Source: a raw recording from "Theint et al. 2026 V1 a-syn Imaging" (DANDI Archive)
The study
The authors inject the primary visual cortex (V1) of Thy1-jRGECO1a mice with alpha-synuclein pre-formed fibrils, which seed aggregates, or a control solution, and image the awake mice through a cranial window over the following months, to ask how cortical alpha-synuclein pathology affects spontaneous and visually evoked neuronal activity.

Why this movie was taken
It is one of many recordings collected for that comparison, and was not chosen for what it shows. The mouse is awake and head-fixed before a black screen, with no grating stimulus, 6 months after injection; the file does not say which injection it got. The field is in the upper layers of V1. Left: jRGECO1a fluorescence, a red calcium indicator that brightens in neurons and their processes when they fire; it does not report aggregates. Right: the same field as dF/F over each pixel's 30th percentile in this clip, black 0% to white +63%; faint flickering grain is photon noise. The clip is an excerpt (raw frames 488-1087 of 3000, 10 Hz), 4 raw frames averaged per movie frame, 0.4 s apart, 0 to 59.6 s. Pixels are 1.1 µm. Frames are rigidly aligned; motion in depth remains and bleaching is uncorrected.

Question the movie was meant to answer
Which cells or processes change in brightness without a visual stimulus, when, how often, and are the changes isolated or shared?

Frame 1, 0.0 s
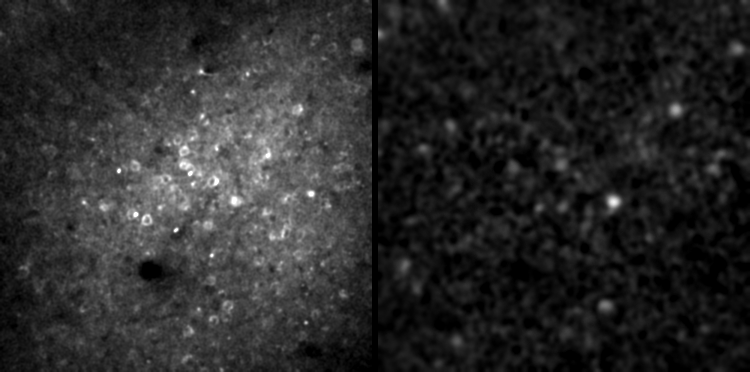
This patch of upper-layer visual cortex holds excitatory neurons, mostly pyramidal cells under the Thy1 promoter, embedded in a neuropil of dendrites and axons. When a neuron spikes, voltage-gated channels admit calcium, which binds jRGECO1a and brightens the cell. In V1 of Thy1-jRGECO1a mice the signal halves within 0.11 to 0.18 s of the last response peak (PMC6181368), so most of a brief burst can be gone one or two movie frames later. Many somata appear as rings because the indicator carries a nuclear export signal. The sharp-edged dark gap below the central cluster is probably a blood vessel, which carries no indicator.

With no grating shown, firing must come from recurrent cortical input, thalamic drive and arousal or movement. Alpha-synuclein pathology could alter that balance; in somatosensory cortex, fibril-seeded mice had more spontaneous and more synchronous activity (PMC8643497). Neither the aggregates nor the injection type can be read here.

At this moment activity is sparse. One soma right of the central cluster is well above its baseline, and a few others, including one toward the upper right and one in the lower field, are modestly raised. Their neighbours and most neuropil sit near baseline, so no population-wide event is under way. Several small, very bright spots show no dF/F rise; they are probably unresponsive indicator trapped in lysosomes, as reported in these lines (PMC6181368), or autofluorescent deposits.

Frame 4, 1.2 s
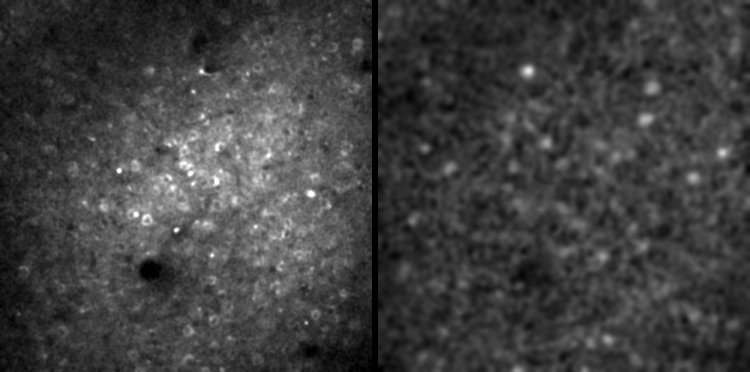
Spontaneous firing passes among different neurons while the surrounding neuropil becomes more active. The soma right of the central cluster is already much dimmer at 0.4 s and near baseline by 0.8 s, as expected when a brief burst ends and calcium is pumped out. Two neurons in and beside the central cluster then peak together at 0.8 s, along with a distant cell toward the lower right. All three have largely faded by 1.2 s, when an upper soma and several cells on the right are raised instead. These short, scattered transients suggest sparse firing; the overlap of a few cells does not establish that they are connected.

The neuropil climbs in steps, from about 6% above baseline at 0.0 s to about 16% at 1.2 s, across most of the field, while the vessel gap stays darker. The cell bodies keep their outlines throughout, so a shift in depth is unlikely to be the cause. This is probably shared calcium entry in many dendrites and axons, perhaps with arousal or movement, which the movie does not record.

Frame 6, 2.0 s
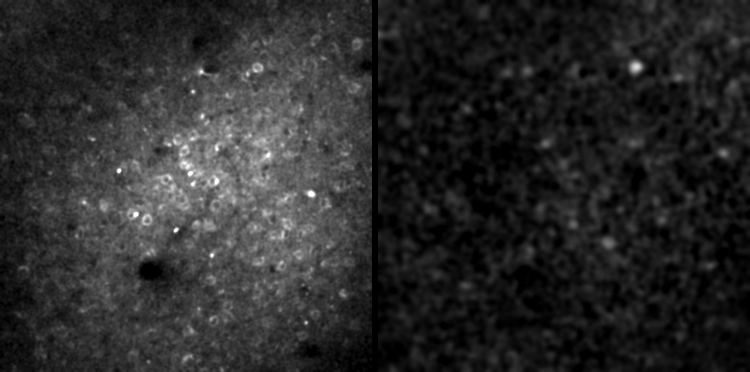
The brief shared rise is ending and the network has returned to sparse firing by individual neurons. The neuropil rise has halved by 1.6 s, to about 8%, and is back at its starting level of about 6% at 2.0 s; most of the somata raised at 1.2 s have dimmed with it. That pace suits calcium clearance, because jRGECO1a in these mice can halve in under 0.2 s, and the tissue keeps its plane. A short volley of shared input to dendrites and axons is therefore the better explanation, though it was brief and its source is not visible.

The clearest new transient is in one ring-shaped soma in the upper right, which is only faintly raised at 1.6 s and bright at 2.0 s, probably from a short burst of spikes. A neuron right of the vessel is modestly raised at 2.0 s, while a nearby one that was brighter at 1.6 s is fading. A cell near the right edge is raised at 1.2 s, inconspicuous at 1.6 s and faintly raised again at 2.0 s; either renewed firing or a small depth movement could explain this.

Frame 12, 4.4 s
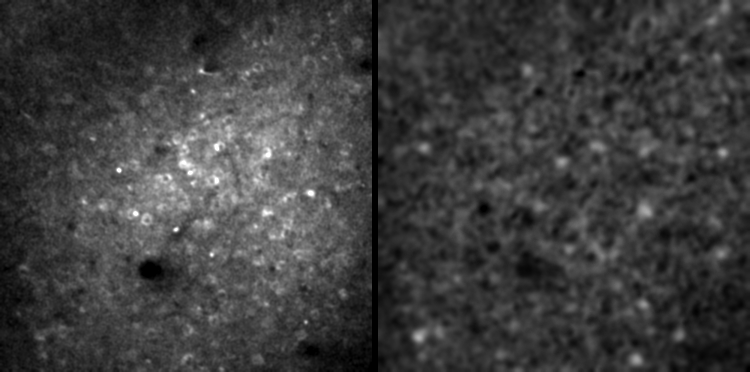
Sparse, mostly unshared firing continues until about 3.2 s, and no soma is clearly active at 3.6 s as the neuropil sinks below baseline. A soma beside the vessel flares at 2.4 s, dims by 2.8 s and is gone by 3.2 s, the decay expected as calcium is cleared after a short burst. A different upper-right neuron from the one bright at 2.0 s then stays raised through 2.8 and 3.2 s, so it probably fired longer or again. A lower-right cell is raised at 2.4 s and again at 4.0 s, suggesting repeat firing. Two neurons in and beside the central cluster brighten at 4.0 s as the neuropil begins to recover.

The widespread rise at 4.4 s, to about 15%, comes with a depth shift: several ring-shaped somata lose definition and others leave dips in dF/F. The neuropil was already rising at 4.0 s while the tissue was still in its usual plane, so shared calcium entry probably contributes as well; the mouse may have moved, with arousal driving both. One of the bright pair at lower left also begins to brighten at 4.0 s, so it may have fired; its partner may have entered the plane.

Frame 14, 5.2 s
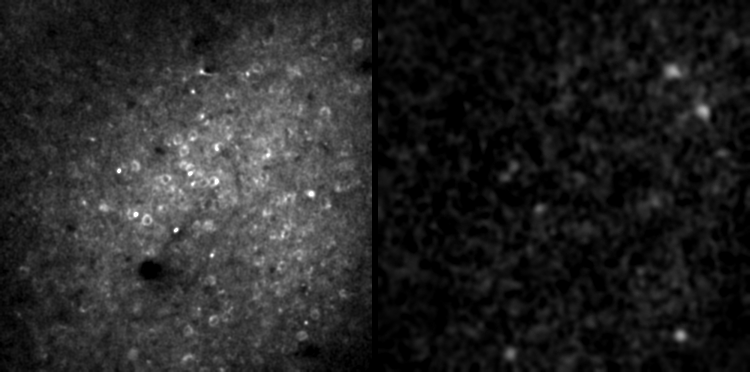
The tissue has settled back toward its usual depth, and sparse firing by separate neurons is again what can be read. Ring-shaped somata left of the central cluster that had vanished are distinct again by 4.8 s, yet the neuropil is still about 8% above baseline then and falls to about 4% by 5.2 s. A rise that outlasts the shift fits a real, shared calcium signal being cleared, so motion alone does not explain the event. One of the lower-left pair likewise stays well raised at 4.8 s with the plane restored and is nearly gone by 5.2 s, which suits a burst decaying better than a cell that had merely drifted into view.

Two upper-right neurons are newly bright at 5.2 s, against quiet neuropil and in sharp focus, so they probably just fired. Another neuron between them and the centre, raised at 4.8 s, has already faded, as has one just above and right of the vessel. A lower-right soma and one near the bottom edge are also raised; the lower-right soma was raised at 4.4 s but not at 4.8 s, so repeat firing is likely.

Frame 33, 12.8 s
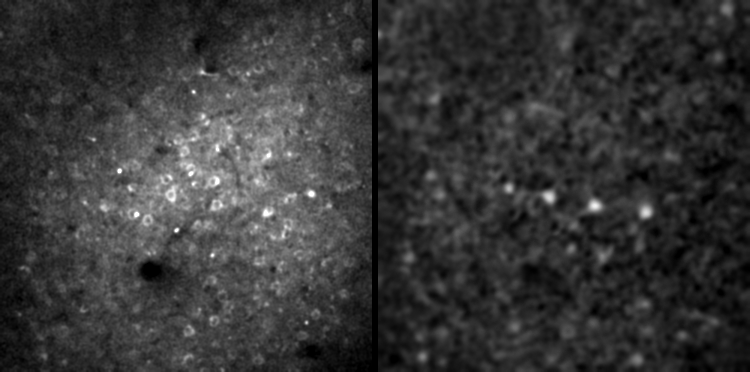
The network passes through a lull and then firing resumes, with some neurons active more than once. From 5.6 to 6.4 s nearly the whole field falls below baseline, by up to about 7%, while somata stay sharp, the plane holds and almost no cell fires. A pause in shared synaptic input is therefore the likelier reading. Neuropil is then raised at 7.6, 10.4 and 12.8 s and lower at 8.8 and 11.6 s.

A neuron right of centre fires from 8.8 to 10.0 s and again at 11.6 s. The strongest response comes at 9.2 s, from a lower-field neuron below and right of the vessel, together with a lower-right cell that stays raised to 10.0 s. An upper-right neuron is active at both 8.8 and 11.6 s, and two central cells, faint at 8.8 s, are brighter at 11.6 s; shared input to a small group is possible. An upper-left neuron flares at 10.4 s.

The row of bright somata at 12.8 s is ambiguous because the plane shifts in that frame: a large ring has newly appeared while a ring to its left has vanished. The rightmost but one was already raised at 12.0 s, so it at least probably fired.

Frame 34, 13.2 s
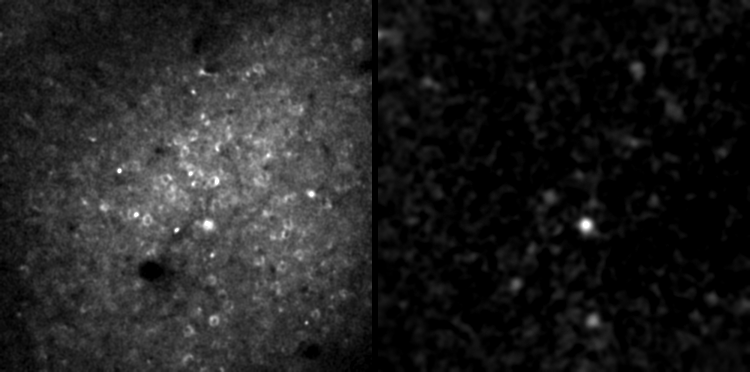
The tissue returns to its usual plane, and one neuron now stands out from a network that is otherwise quiet. Most of the row raised at 12.8 s loses its dF/F rise within 0.4 s, and the large ring becomes indistinct in the jRGECO1a image although a weak rise persists there. The return of the plane explains the vanishing outlines, while some of the lost signal may be calcium clearance, which can remove more than half of a transient in one frame. The neuropil falls from about 12% above baseline to near baseline. Because its rise lasted only as long as the shift, shared input and motion remain hard to separate in this event.

One soma just above and right of the vessel is now by far the brightest. It appears as a filled disc after only a small rise at 12.0 s, and it does so as the plane returns to normal rather than as it departs, so a strong burst is more likely than entry into the plane. A soma below and right of the vessel, the strong responder of 9.2 s, is modestly active too: its ring stays recognisable in both frames while its dF/F rises against the falling neuropil.

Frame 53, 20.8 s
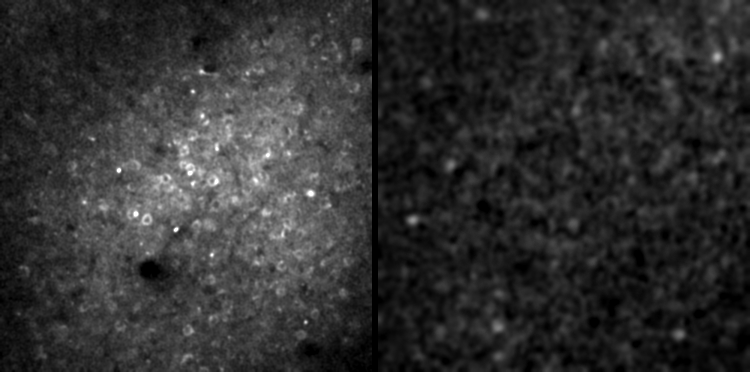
Individual neurons keep firing sparsely, and a few do so repeatedly, while neuropil activity rises and falls around them. The neuron right of centre that was active at 8.8 and 11.6 s fires again from 14.0 to 15.2 s, peaking at 14.8 s, and once more at 18.4 s, when a central cell accompanies it as it did at 11.6 s. The clearest single transient is in an upper-right neuron at 15.6 s. Its ring stays recognisable before and after, and it brightens strongly against quiet neuropil, so it probably fired a burst without any broad rise in local activity.

Neuropil then dips about 8% below baseline at 16.0 s. At 16.8 s activity is more shared, with modest rises in somata of the central cluster, near the vessel and along the lower field, including the soma below and right of the vessel that was active at 13.2 s.

By 19.2 to 19.6 s nearly the whole field is below baseline, somata stay sharp and none is clearly active, so reduced shared input is plausible. Three widely separated neurons fire together at 20.0 s, as the neuropil starts to recover, and the diffuse recovery at 20.8 s outlasts two of them.

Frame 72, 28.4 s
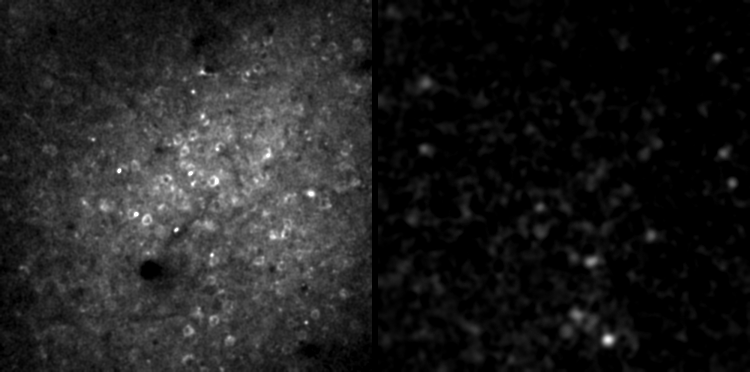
Several neurons take turns firing while the tissue becomes unusually steady. One neuron right of the central cluster is modestly raised from 22.0 to 24.8 s, strongest near 23.6 s with brief dips between, and gone by 26.0 s. That outlasts the decay of one burst, so it probably fired repeatedly. It keeps rising while neuropil jumps to about 12% above baseline at 22.4 s and falls back, so it does not simply follow the background. Several other somata, mostly in the lower half, join it at 23.2 s.

Stronger events are briefer. A lower-right neuron fires at 24.4 s and fades over 0.8 s, and two upper-right neighbours brighten together at 25.2 s. An upper-left neuron, inconspicuous at 26.0 s, is bright at 27.2 s and much weaker by 28.0 s, consistent with a burst followed by calcium clearance. A soma right of the vessel is raised at 24.8 and 28.4 s.

The brightest cell at 28.4 s lies near the bottom. It brightens by about half within 0.4 s while the plane holds steady, so a burst is the better explanation even though its ring is newly distinct.

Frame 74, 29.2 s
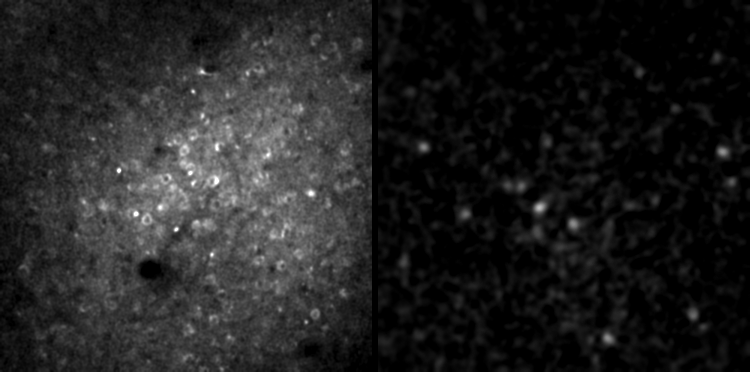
Activity remains sparse and passes from the lower field toward the centre as separate neurons fire and fade. The bottom neuron is still bright at 28.8 s and about half as strong by 29.2 s. The tissue holds its plane at 28.8 s and changes only slightly at 29.2 s, so this looks mainly like a burst being cleared, and the softer ring partly reflects the cell's lower calcium. A small depth shift may be starting at 29.2 s, when two rings to its left also lose definition.

A soma above the vessel, faintly raised at 28.4 and 28.8 s, brightens clearly at 29.2 s. A neuron to its right rises by 28.8 s and remains raised. Both probably fired, the second before any change of plane; their overlap alone is weak evidence for shared input.

A left-hand neuron and a pair near the right edge stay raised throughout, so repeated firing is plausible. The soma right of the vessel fades by 28.8 s, in a stable plane, which fits calcium clearance. Neuropil stays near baseline, so no broad volley accompanies these cells.

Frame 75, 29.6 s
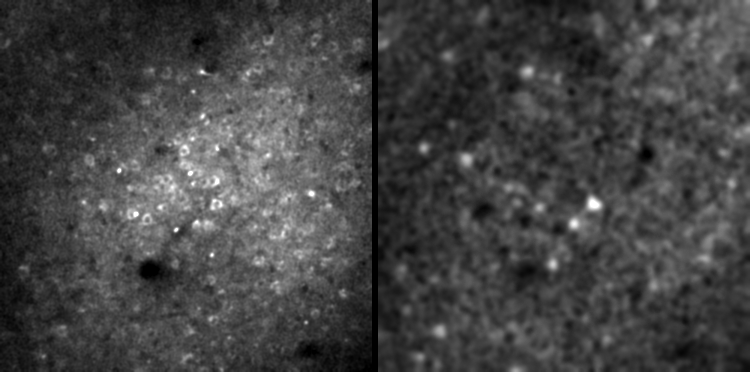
The neuropil lights up across the field, probably through shared calcium entry into dendrites and axons, and the tissue shifts in depth at the same moment. Within 0.4 s the neuropil goes from near baseline to about 17% above it, the largest rise so far, most strongly toward the upper right. Comparable but somewhat smaller rises at 1.2, 7.6 and 22.4 s came without a change of plane, so a depth shift is not needed to produce one. A movement with arousal could cause both effects, as considered at 4.4 s.

Some rings in the lower right do fade from the jRGECO1a image, and new ones appear, which shows that the plane changed. The sharp dF/F dip right of the central cluster is less telling: that soma's fluorescence hardly changes while the tissue around it brightens, as expected of a silent cell in active neuropil, though replacement by bright neuropil could look the same.

The strongest new signal, right of the central cluster, comes with a newly distinct ring, as do signals at the left and beside the vessel. These cells may have entered the plane rather than fired. The neighbour just below the strongest one was already raised and stays bright, so continued firing is more plausible there.

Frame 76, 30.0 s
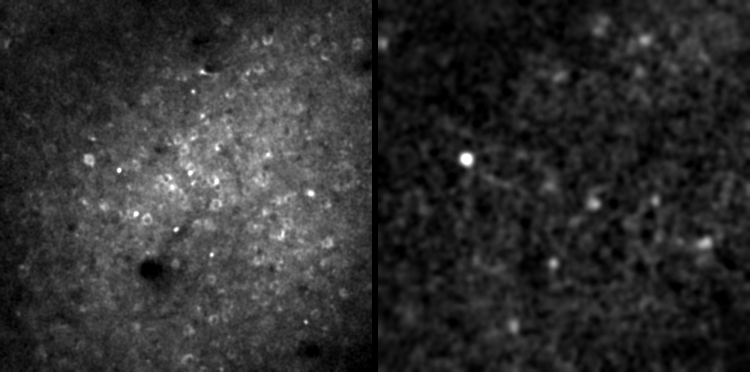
The shared neuropil calcium is being cleared, and one neuron on the left now dominates otherwise sparse activity. The neuropil rise halves within 0.4 s, from about 17% to about 8%, at a pace that suits jRGECO1a. The soma that had left a dip right of the central cluster stands out again as the tissue around it dims, but the overall pattern of cell bodies remains different from that of the seconds before 29.2 s. Because the neuropil falls while the tissue is still displaced, the rise at 29.6 s was probably not just the depth shift, and a brief volley, perhaps arousal-related, is favoured.

The left neuron was already a visible, raised ring and brightens further into a filled disc against falling neuropil. A burst of spikes is therefore likely, although a cut through more of its cytoplasm could add to the signal.

The strongest cell right of the central cluster dims and its lower neighbour nearly loses its rise, as calcium clearance would produce. The soma beside the vessel stays raised, so it probably fired. A right-hand soma brightens as its ring sharpens in the displaced plane, so its firing is uncertain.

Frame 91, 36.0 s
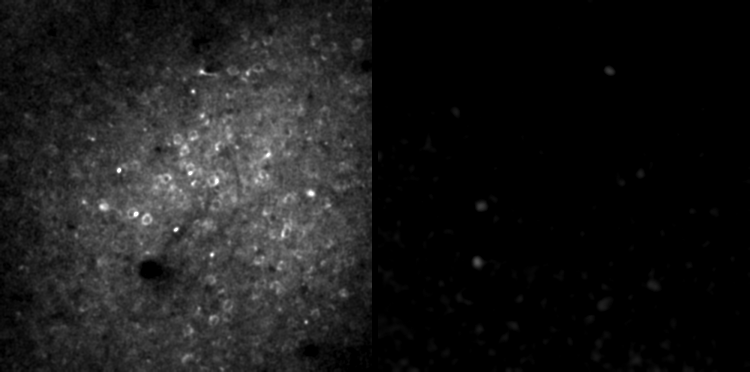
Shared neuropil activity ebbs over this interval while a series of neurons fire, mostly at different times. The left neuron that dominated at 30.0 s has halved by 30.4 s and is nearly gone by 30.8 s, as calcium clearance predicts. Several other cells brighten at 30.8 and 31.6 s, but the plane is still displaced, so some may simply have come into view.

The strongest event is in the lower field. One of an adjacent pair, already bright at 32.8 s, nearly doubles its fluorescence by 33.6 s, then loses most of that by 34.0 s; its partner peaks at 32.8 s and fades. A neuron beside the upper dark gap starts to fire at 32.8 s and is bright again at 35.6 s, and an upper-right neighbour flares alone at 34.0 s. The right-hand soma seen at 30.0 s peaks again at 34.8 s, and a left-hand soma stays raised from 34.0 to 36.0 s against falling neuropil, which suggests repeated spiking.

By 34.0 s most neuropil is below baseline, and it is lowest at 36.0 s, by about 5%. The plane is settling by about 35 s, so motion may contribute earlier, but reduced shared input is the likelier cause of the trough at 36.0 s.

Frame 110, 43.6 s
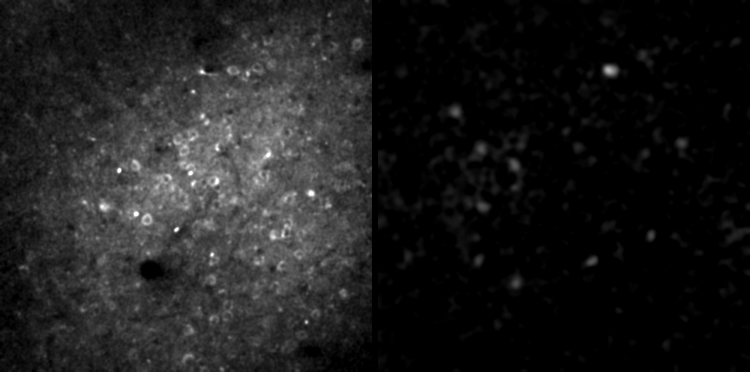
One upper-field neuron now fires in repeated bouts while the active set around it changes. Its ring stays in view beside the upper dark gap. It is modestly raised at 36.0 s, strong at 37.2 to 37.6 s, silent at 38.4 to 38.8 s, at its peak at 39.6 s, and stays raised until 43.6 s with further peaks at 41.6 and 42.8 s. At least three bouts of spiking are likely, since one burst should decay within a second.

Other responses are briefer. Two upper neurons flare, one at 36.4 s and again at 40.4 s, the other, toward the upper right, only at 37.6 s. A soma at the vessel's lower edge fires at 37.2 s and again at 43.2 s, with a fading tail at 43.6 s. The right-of-centre neuron active earlier is bright at 40.8 and 41.2 s and much weaker afterwards. Two left-central somata rise together at 42.4 s.

Neuropil rises at 37.2 s, sinks at 38.8 s to its lowest level so far, about 10% below baseline, with almost no soma active, and recovers by 39.2 s, just before the upper neuron's strongest burst. The plane is largely steady here, so a pause and return of shared input is the better reading.

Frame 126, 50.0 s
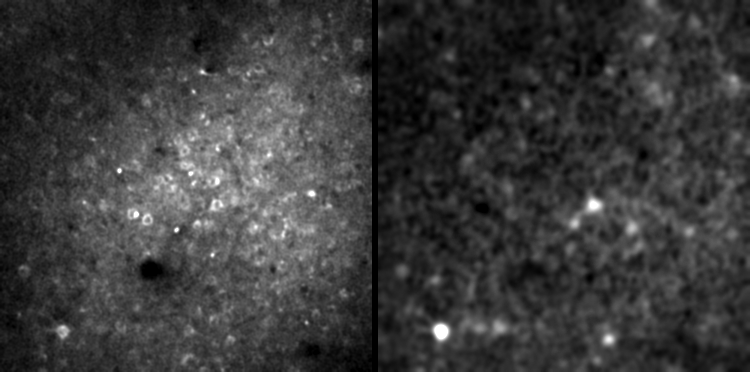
The network keeps firing sparsely until a widespread neuropil rise at 50.0 s. A lower-right neuron fires a strong, isolated burst at 44.4 s and is silent again by 45.2 s. The best transient is in an upper-left neuron, the one that flared at 10.4 s: faintly raised at 46.8 s, it is bright at 47.2 to 48.0 s, peaking at 47.6 s against low neuropil, and is fading at 48.8 s with its soma still visible. A short run of spiking followed by calcium clearance fits well. A right-edge neuron is raised from 46.8 s, peaks at 48.4 s and has mostly faded by 48.8 s, while a soma right of the central cluster holds its rise from 47.6 to 48.8 s, so the overlap is only partial. Another lower-right cell, near the bottom, is raised at 44.8 s, loses that rise at 45.6 s and is brightest at 46.8 s; the plane is steady, so repeat firing is likely.

The plane begins to drift after 48 s. At 50.0 s the neuropil jumps to about 12% above baseline and a lower-left cell more than doubles its fluorescence, the largest single response so far. A burst is plausible, but it and the strongest central cell could also have entered the shifted plane. Two somata that leave dips may simply be silent cells in brighter neuropil.

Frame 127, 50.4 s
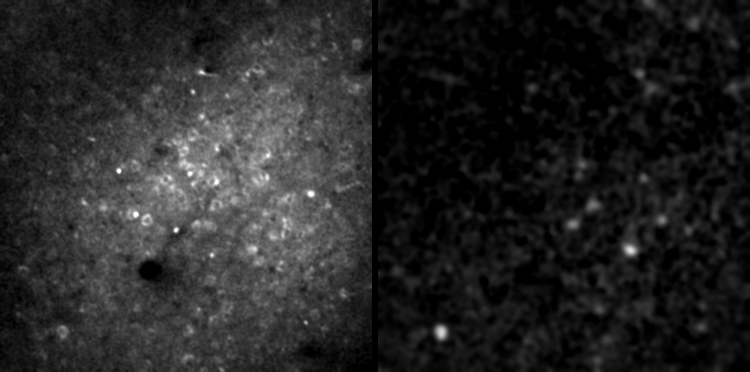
The shared neuropil calcium is cleared within 0.4 s, from about 12% to about 3% above baseline, and sparse activity in separate neurons is again what can be read. Two somata that had left dips stand out again and a thin capillary line sharpens above the vessel, but the pattern of cell bodies does not return to the one seen before 48 s, so the tissue remains displaced. As at 30.0 s, neuropil that falls without the tissue coming back argues that the rise itself was mostly a brief volley rather than motion.

The lower-left cell still has about half of its rise and its ring is clear, the course expected as calcium is cleared after a strong burst; it now looks much more like a cell that fired than one that drifted into view. The strongest central cell also dims by about half, which fits clearance or a further small shift. Its lower-left neighbour holds its rise against the falling background, making recent firing plausible there.

A soma right of the vessel becomes the brightest in its area as a compact disc; a new burst is likely, though with the plane unsettled this is not certain.

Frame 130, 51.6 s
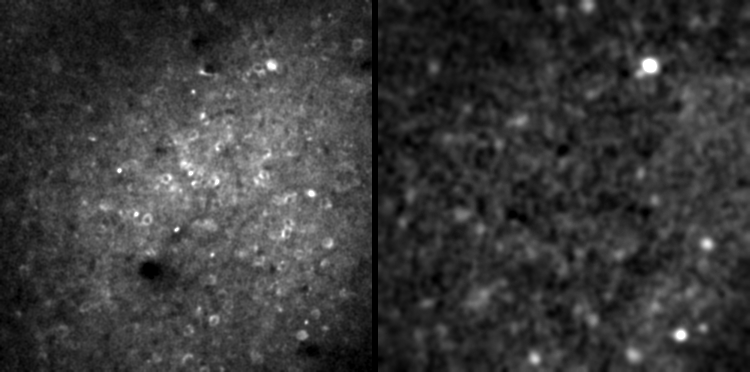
The network quiets briefly, and then firing returns in a largely different and unusually large set of neurons. By 50.8 s neuropil is near baseline. The lower-left soma and the one right of the vessel weaken together, and the latter loses its rise by 51.2 s, as calcium clearance after a burst predicts.

At 51.2 s a central-cluster neuron flares with about fifteen other cells, mostly on the right and along the lower field, while neuropil is only slightly raised. This is the broadest simultaneous somatic brightening so far and exceeds what independent firing would be expected to give, but the tissue is still displaced, so some cells may have come into view. The central neuron's rise is gone at 51.6 s, which is fast but possible for a brief burst.

Neuropil follows at 51.6 s, about 13% above baseline and stronger on the right, while the capillary line above the vessel fades. An upper-right neuron, also bright at 34.0 and 42.8 s, is by far the brightest, as a filled disc. Its earlier activity and the recognisable rings around it favour a strong burst. Two cells toward the lower right also brighten. A shared volley is plausible, with depth motion adding uncertainty about individual cells.

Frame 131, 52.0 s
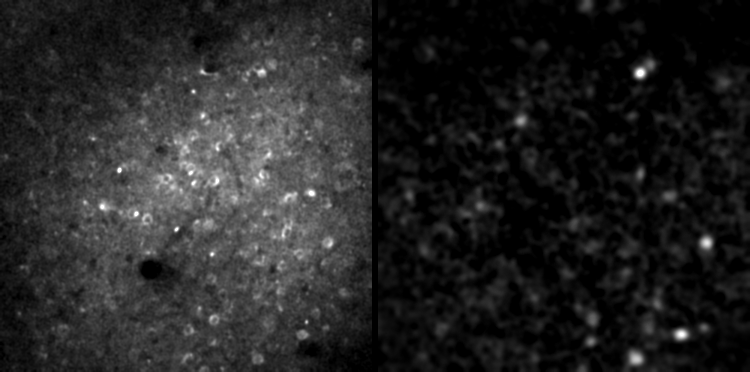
The shared neuropil rise is cleared again within 0.4 s, leaving a few neurons with raised calcium. The neuropil falls from about 13% to about 3% above baseline, while the pattern of cell bodies stays unlike that of the stable seconds before 48 s. The tissue has therefore not returned to its usual plane, and calcium clearance explains the fall better than refocusing does.

The upper-right neuron that dominated at 51.6 s is down to about a quarter of its rise. Such a drop within one frame is within the range of other bursts here, for example the upper-right cell at 15.6 s, so a brief, strong burst remains the simplest explanation. Its lower-left neighbour, faintly raised before, is now the brighter of the two, probably from a burst of its own.

A right-hand soma and one lower right stay recognisable and strongly raised against falling neuropil, so recent firing is plausible in both. A left-hand bright cell is distinct again with only a weak dF/F rise, as a structure moving through the plane would be. A lower-field cell loses its rise, while another near the bottom edge brightens slightly, so their firing remains uncertain.

